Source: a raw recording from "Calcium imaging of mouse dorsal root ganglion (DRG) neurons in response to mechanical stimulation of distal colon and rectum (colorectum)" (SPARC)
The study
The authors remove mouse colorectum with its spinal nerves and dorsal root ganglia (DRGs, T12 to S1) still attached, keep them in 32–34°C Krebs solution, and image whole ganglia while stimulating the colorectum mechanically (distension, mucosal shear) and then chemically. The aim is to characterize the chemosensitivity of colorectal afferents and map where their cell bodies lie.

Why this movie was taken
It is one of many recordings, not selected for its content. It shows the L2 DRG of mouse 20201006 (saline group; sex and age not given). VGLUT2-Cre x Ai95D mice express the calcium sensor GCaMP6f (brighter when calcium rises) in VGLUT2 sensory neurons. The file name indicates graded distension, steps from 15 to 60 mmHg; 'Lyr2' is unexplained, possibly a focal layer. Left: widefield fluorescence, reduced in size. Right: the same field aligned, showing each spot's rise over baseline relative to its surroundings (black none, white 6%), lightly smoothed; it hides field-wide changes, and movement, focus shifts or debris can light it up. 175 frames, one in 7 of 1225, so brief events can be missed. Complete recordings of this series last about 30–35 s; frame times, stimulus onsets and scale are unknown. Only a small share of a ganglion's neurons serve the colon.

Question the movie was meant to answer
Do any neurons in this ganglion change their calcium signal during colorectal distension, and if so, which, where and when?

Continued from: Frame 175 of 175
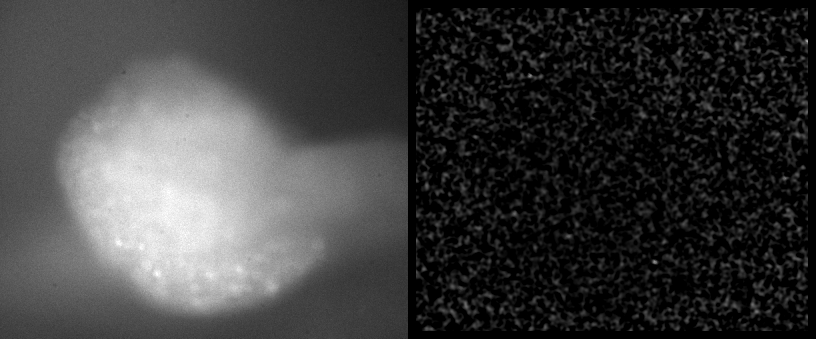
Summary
The L2 ganglion holds sensory somata, of which a small share may serve the colon. Distension should open mechanically gated channels in colonic endings; spikes reaching the soma would admit calcium and brighten GCaMP6f. No visible soma did this convincingly. The bright marginal somata stayed within 1% of their usual local brightness from frame 1 to frame 175 (about 30–35 s, if the recording has the usual length).

The tissue moved instead, in four abrupt, growing steps relative to dust fixed on the optics. The ganglion was displaced toward its nerve and across it during frames 9–31, 40–64, 73–97 and 105–129, starting at about 1.5, 7, 13 and 19 s. Each hold lasted about 4–5 s, with rests of about 1.5 s. The displacement was roughly 0.2, 0.35, 0.5 and 0.75 of a soma diameter. After frame 130 the tissue recoiled, and by about frame 168 it was almost back. A similar mouse preparation used 15, 30, 45 and 60 mmHg steps of 5 s [PMC6513768], and another recording of this ganglion and one from a second mouse show the same four-step timing. The holds therefore probably mark the distension steps.

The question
The movie answers the question partly: no neuron in focus shows a convincing calcium rise during any of the four probable distension steps, or after them. The pinpoints seen at frames 63, 85 and 120 lie beside dust, some over bath, and recur at the same places in recordings of other tissue. A band along the ganglion's edge brightens with each hold, but it is an edge shift and not a cell. A local soma rise of about 2% lasting 0.7 s or longer would have stood out, and a T12 ganglion in the same dataset does show such soma-sized rises. I therefore cannot name a responding cell, place or time. No pressure record confirms the steps. Deep, blurred neurons, sparse firing, transients between sampled frames and rises shared across the field could be missed, so the movie cannot show that L2 lacks distension-sensitive neurons. Few may be expected: tracing from mouse distal colon found most neurons in L6, fewer in S1 and T13–L1, and did not list L2 [PMC11263295].

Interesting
1. Ganglion movement may serve as a built-in stimulus clock. Four equal holds with growing displacement are certain; that they track pressure is likely but unconfirmed. After larger pulls the tissue returned less completely and then crept back, as viscoelastic tissue would. Recording pressure alongside, plus a trial without distension, would test it.

2. The ganglion and nerve moved by up to three quarters of a soma diameter without a detectable burst of somatic firing. Sensory somata and axons here may tolerate gentle traction, whereas in mice chronically compressed ganglia contain spontaneously active neurons [PMC4565551]. Confidence is low, because the force is unknown. Calibrated nerve pulls, with potassium depolarization afterward to confirm that the neurons can respond, would test it.

3. Bright, distinct somata cluster along the margin away from the nerve. In the other recording of this ganglion, bright somata appear in the interior instead, so focal depth probably explains much of the pattern, although higher sensor expression or resting calcium could add to it. Confocal stacks with a calcium-independent reference and injury markers would separate these explanations.

